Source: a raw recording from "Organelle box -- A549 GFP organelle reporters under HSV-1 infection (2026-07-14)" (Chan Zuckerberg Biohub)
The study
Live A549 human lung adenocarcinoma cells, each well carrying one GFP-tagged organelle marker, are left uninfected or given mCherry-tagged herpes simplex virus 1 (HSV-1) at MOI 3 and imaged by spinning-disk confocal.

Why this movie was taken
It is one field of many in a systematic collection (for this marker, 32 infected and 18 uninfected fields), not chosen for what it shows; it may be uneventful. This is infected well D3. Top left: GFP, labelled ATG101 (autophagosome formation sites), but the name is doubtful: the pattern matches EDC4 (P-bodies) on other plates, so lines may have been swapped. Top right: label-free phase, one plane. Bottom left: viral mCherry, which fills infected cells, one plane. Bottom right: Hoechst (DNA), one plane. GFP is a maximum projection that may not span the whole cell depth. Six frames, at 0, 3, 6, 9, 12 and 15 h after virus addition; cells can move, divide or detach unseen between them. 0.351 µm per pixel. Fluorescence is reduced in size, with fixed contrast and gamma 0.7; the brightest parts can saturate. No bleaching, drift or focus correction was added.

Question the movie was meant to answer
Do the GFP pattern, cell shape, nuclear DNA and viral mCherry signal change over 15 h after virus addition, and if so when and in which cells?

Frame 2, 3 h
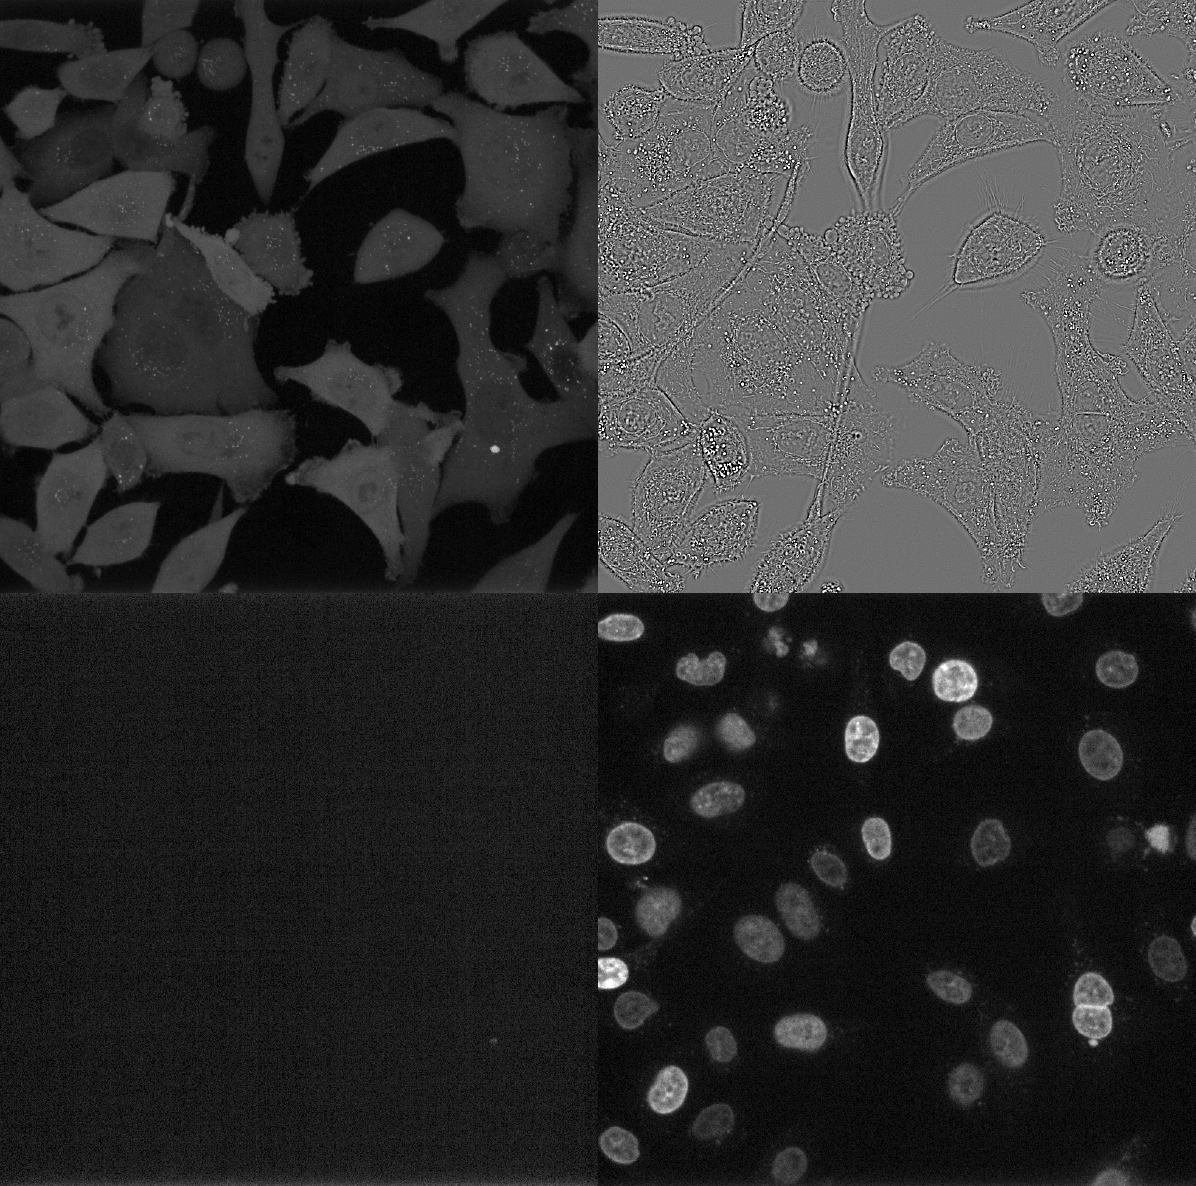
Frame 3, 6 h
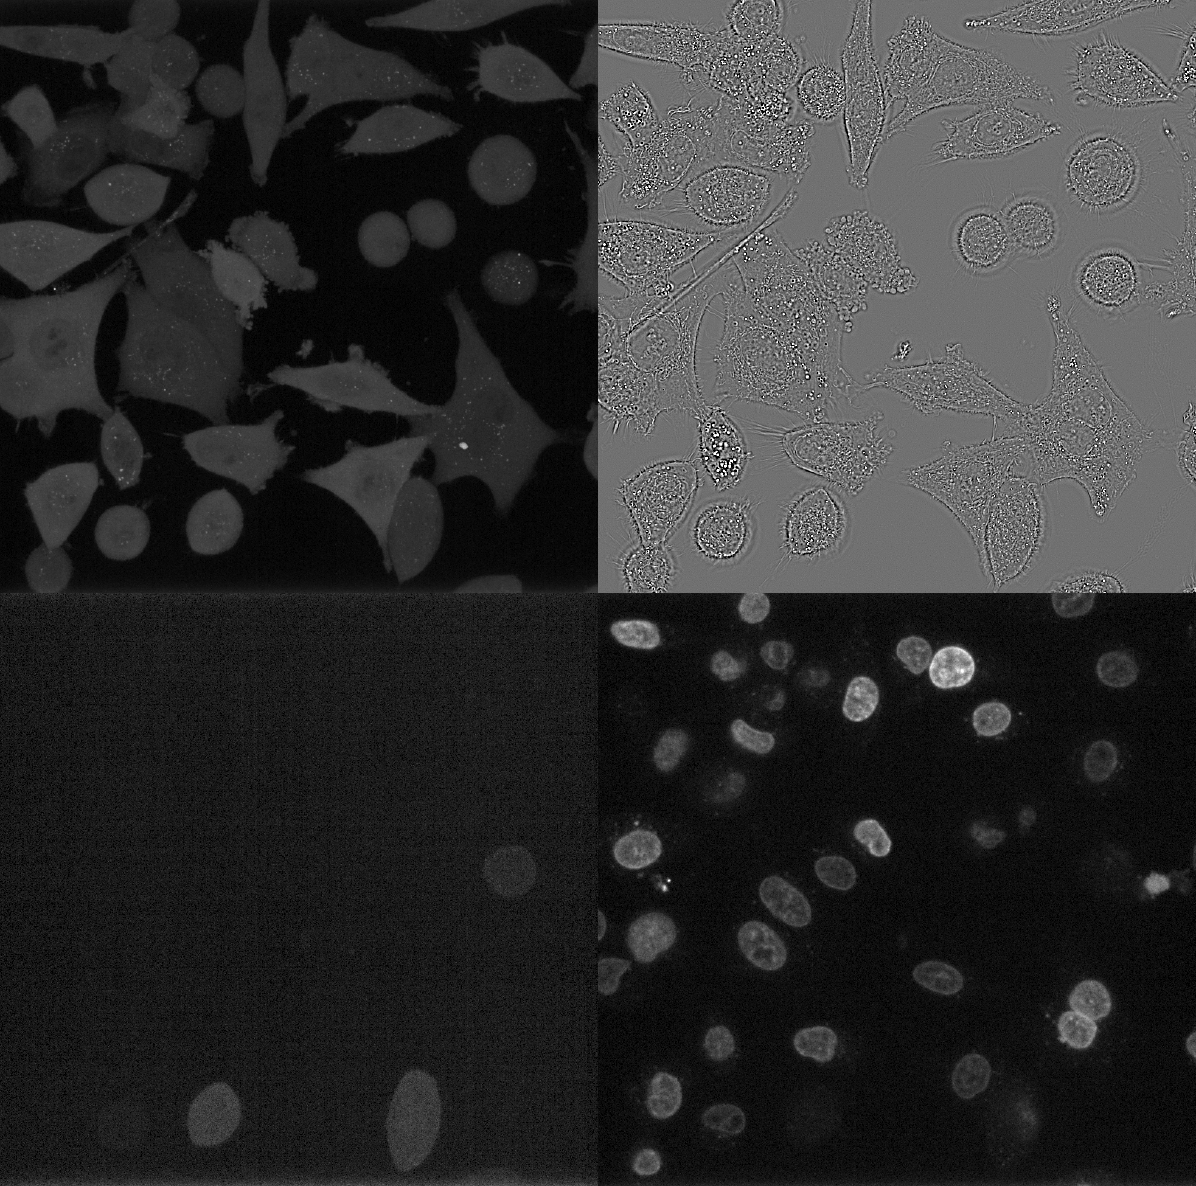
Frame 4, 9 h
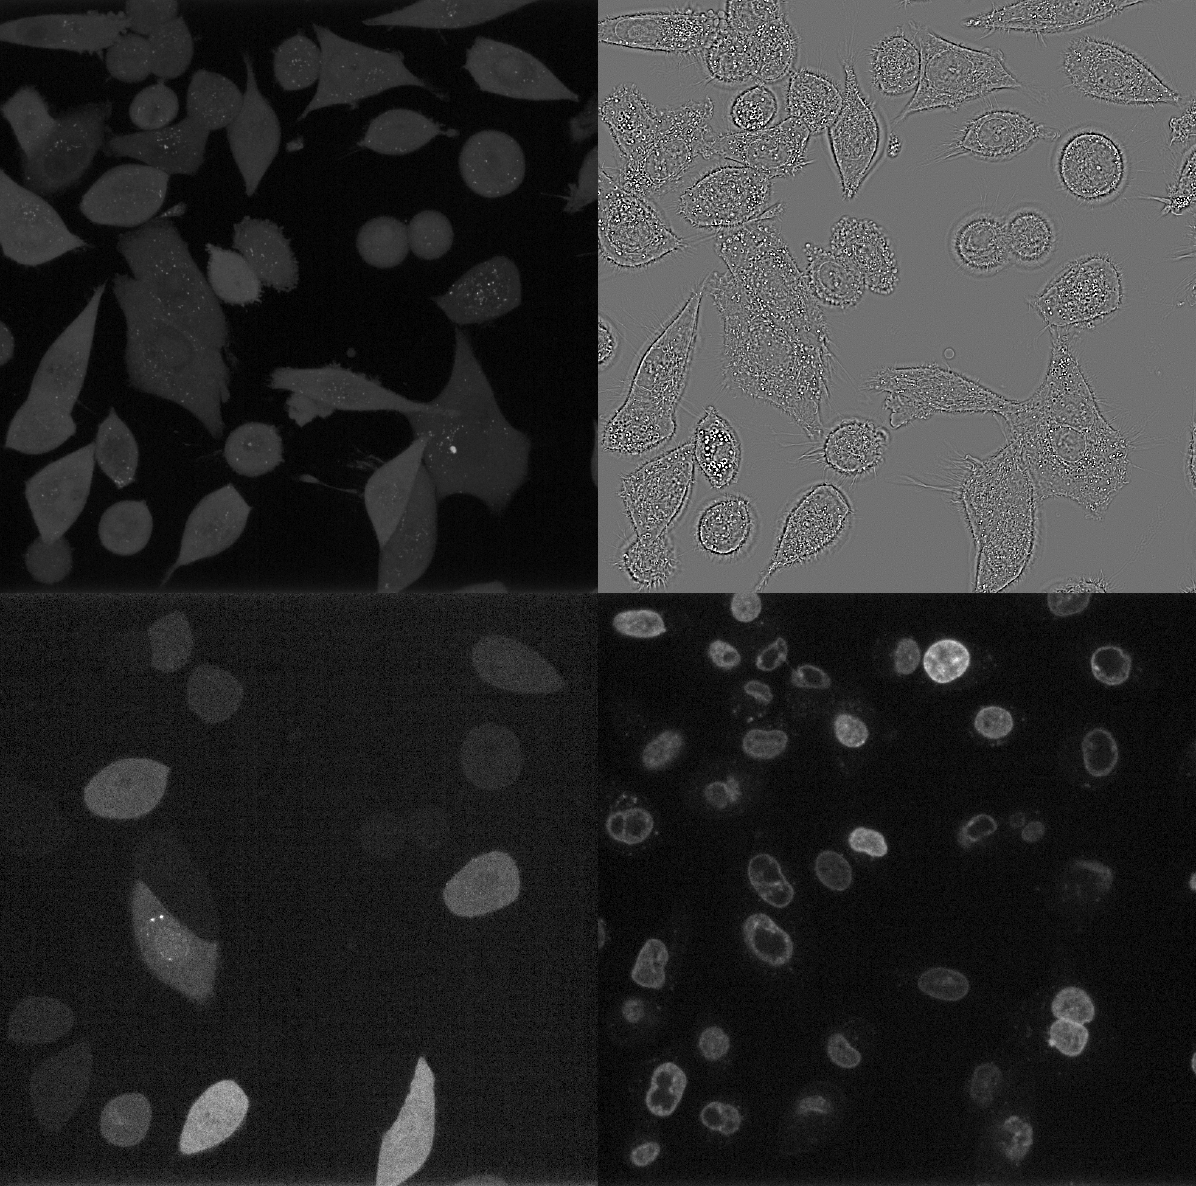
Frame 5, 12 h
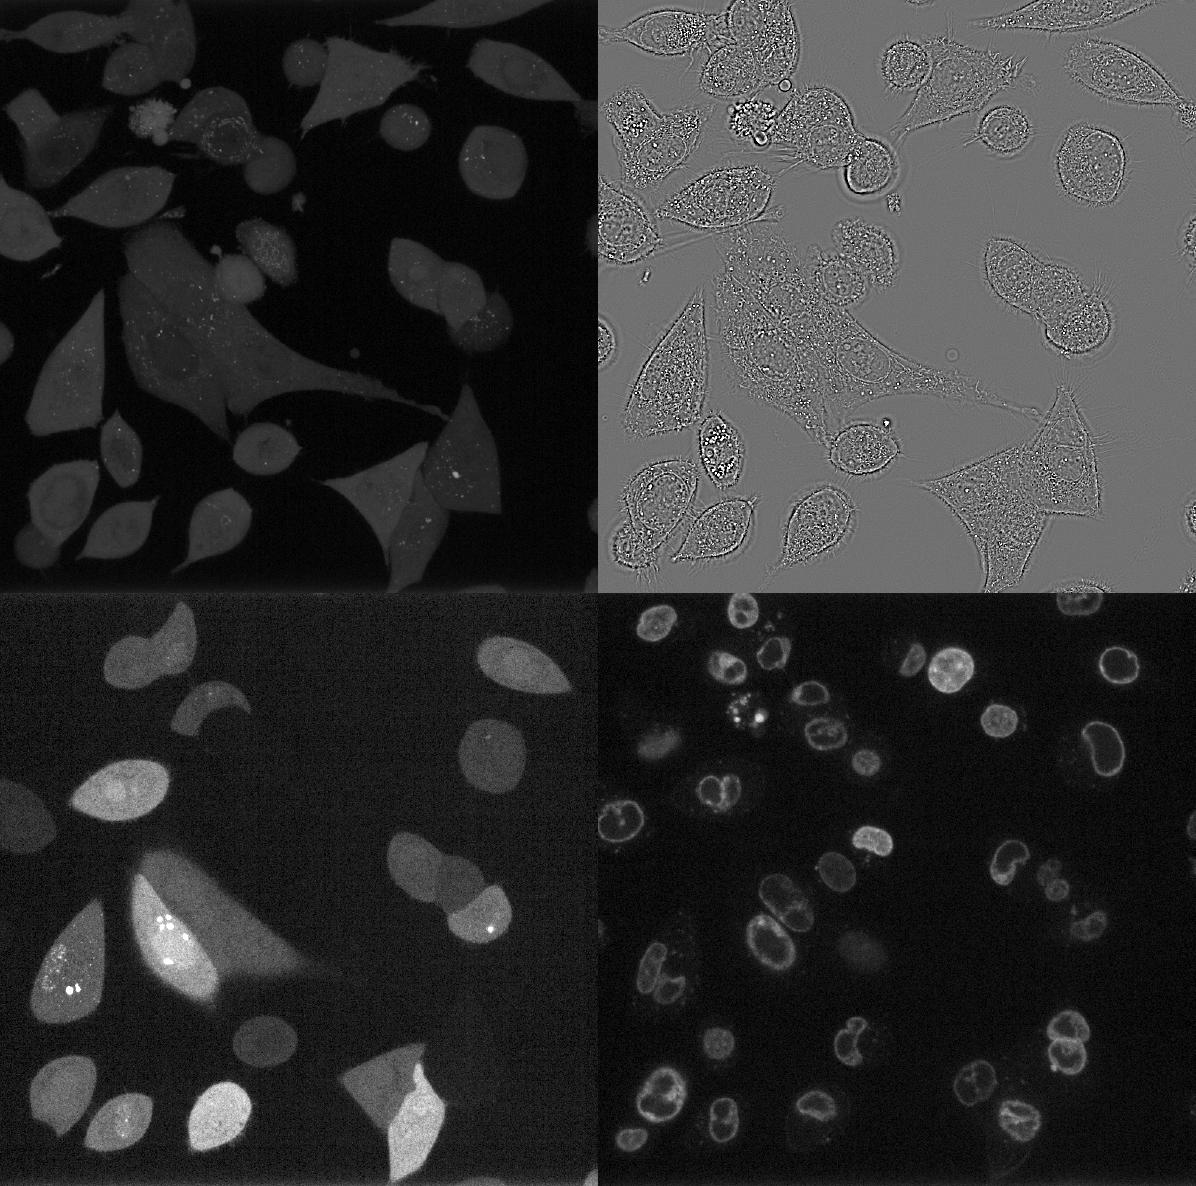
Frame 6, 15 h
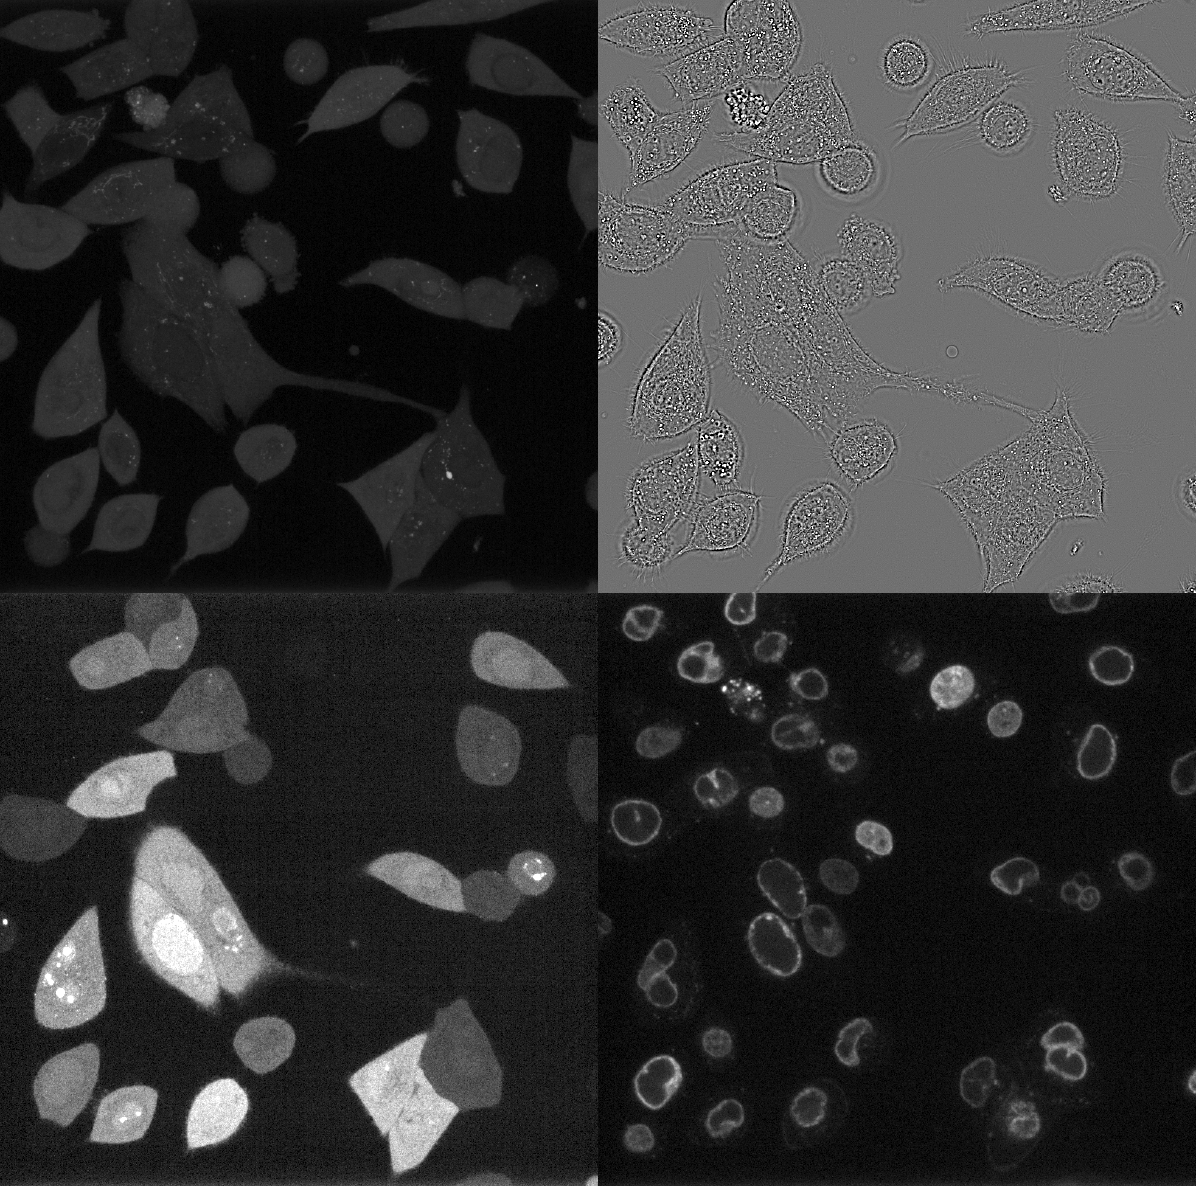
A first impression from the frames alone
GFP marker moves from puncta into threads and networks in some cells. Seen: curved threads, a ring and meshes absent earlier, in cells with and without mCherry; the ring later gives way to larger spots and the mesh fades, so the state is transient. Per the earlier comparison, threads occur in two other infected fields and not in three uninfected ones. Established: neither P-bodies nor ATG101 initiation sites normally form long threads. Inference: the marker may be recruited to a tubular organelle (ER, mitochondria) or assemble into filaments, before or independently of reporter expression. It may be a clue to the doubtful marker identity.

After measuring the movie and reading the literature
Dotted cell marker forms threads during herpes infection
From about 9 hours after herpes virus is added, a green-tagged protein that normally sits in small dots lines up in curved threads and networks in a minority of cells (5 of 56 sampled at 15 hours, against 0 of 56 uninfected), and neither the cause nor the nature of the threads has been tested.

The decisive tests cannot be run here: untagged infected cells, organelle co-labels, sequence of the tagged locus, inactivated virus. What follows establishes the pattern, not its cause.

The tagged protein normally forms small cytoplasmic dots, and in this field it still does at 9 h. At 12 h one cell has a ring of curved segments around its nucleus and a blebbed cell has a mesh; at 15 h a third cell has a branching network, a fourth a long arc over its nucleus, and at least two more have threads. Ring and mesh are mostly gone three hours later. The first reader's description is right.

Threads occur in 3 of 3 infected fields from two wells, as early as 9 h in one, and in 0 of 3 uninfected fields from two wells. Among the most line-like places, scored in shuffled order, 20 of 40 late infected tiles held threads, against 0 of 40 uninfected and 0 of 16 at 0 h; these are about 16 cells. Drawn at random at 15 h, 5 of 56 infected and 0 of 56 uninfected cells had them, p = 0.057. Threads are therefore uncommon at any one time, and the random sample alone is not conclusive. I had seen the frames before scoring.

The link to viral expression within a field is weak. In the random sample threads were in 3 of 41 mCherry-positive and 2 of 15 mCherry-low cells. The ring cell was infected before mCherry showed, as its DNA was already at the nuclear rim, but the network and mesh cells have ordinary DNA and stay negative. They may be early, abortively infected or stressed. Infected wells also lose cells while controls fill up.

Branching and ring shapes suggest a tubular organelle (inference). Threads stand out more where the cytosol is dim, as recruitment predicts, but mitochondrial autofluorescence predicts this too. Projection could join dots in thick cells, yet crowded dots at 0 h never looked threaded, and the lines are long and branched. Two automatic measures were unhelpful or unspecific. I put recruitment to membrane at about 42%.

The record reports no result and has no paper. The nearest paper opened shows ATG13, ATG101's partner, as puncta on tubulovesicular membrane; another shows HSV-1 stimulating LC3 lipidation. What remains new is the long, transient threads in HSV-1-infected wells, found in no paper by ten abstract-level searches.

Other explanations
1. Autofluorescent mitochondria in stressed cells of a weakly tagged line, about 25%. For: mesh and network look mitochondrial; threads stand out in dim cells, including a very dim, mCherry-negative cell in C3_8. Against: many cells show only one or two threads; the two followed structures faded within 3 h. Not testable without untagged cells.
2. Stress, death or loss of neighbours in the infected wells, rather than viral gene expression, about 18%. For: 2 of 5 thread cells in the random sample are mCherry-low; the mesh cell is blebbed; cell cover falls from 0.72 to 0.34 in the main field and rises in controls. Against: about 13 of 16 thread cells in test A are mCherry-positive, and the blebbed cell seen in control A3_7 shows none, one cell only.
3. Filaments assembled by the protein itself, about 10%. For: P-body-like start. Against: branching mesh and nuclear ring; no precedent found in the searches.
4. Image artefact, about 5%. Rows of puncta or the maximum projection of thicker, rounded cells could join separate dots into lines. Against: long continuous curves and branches, in flat cells too; dense puncta at 0 h were never scored as threads (0 of 16); no matching line in mCherry, Hoechst or phase in the cells shown.

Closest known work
Nearest opened: PMC4987534 (passages read). ATG13, partner of ATG101, marks puncta at tubulovesicular membrane near ER and mitochondria in starved cells; crescents and rings are within one punctum. Same: the ATG101 complex meets tubulovesicular membrane. Left as new: threads many micrometres long, in HSV-1-infected wells, transient; only if the signal is the tag.
PMC9417302 (passages read): HSV-1 stimulates LC3 lipidation; STING signalling uses ERGIC membrane for LC3, without needing ULK. Same: HSV-1 and an autophagy protein on secretory membrane. Differs: autophagosomes, not threads; ULK independence argues against a simple ATG101 link.
Not opened, search abstracts only: PMC6418312 (cytomegalovirus, LC3 vesicles at a juxtanuclear ring); PMC9987799 (EDC4 and P-body assembly); PMC8767106 (RNA granules and KSHV, review); PMC2882321 (ICP0 dismantles microtubules); PMC3471854 (mitochondrial autofluorescence seen with GFP filters in Leishmania).

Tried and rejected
Connected-component elongation count: no separation, puncta merge and edges count. Ridge density alone: high on dense puncta at 0 h, so not used as proof. Random-cell scoring, added on review: right direction but weak, 5 of 56 against 0 of 56, p = 0.057, and no excess in mCherry-positive cells. Bleed-through and phase counterpart: none seen. Saturation: thread levels are well below it. Correlation with cytosolic signal: cannot tell recruitment from autofluorescence. Ten searches found no matching report; an eleventh was refused.

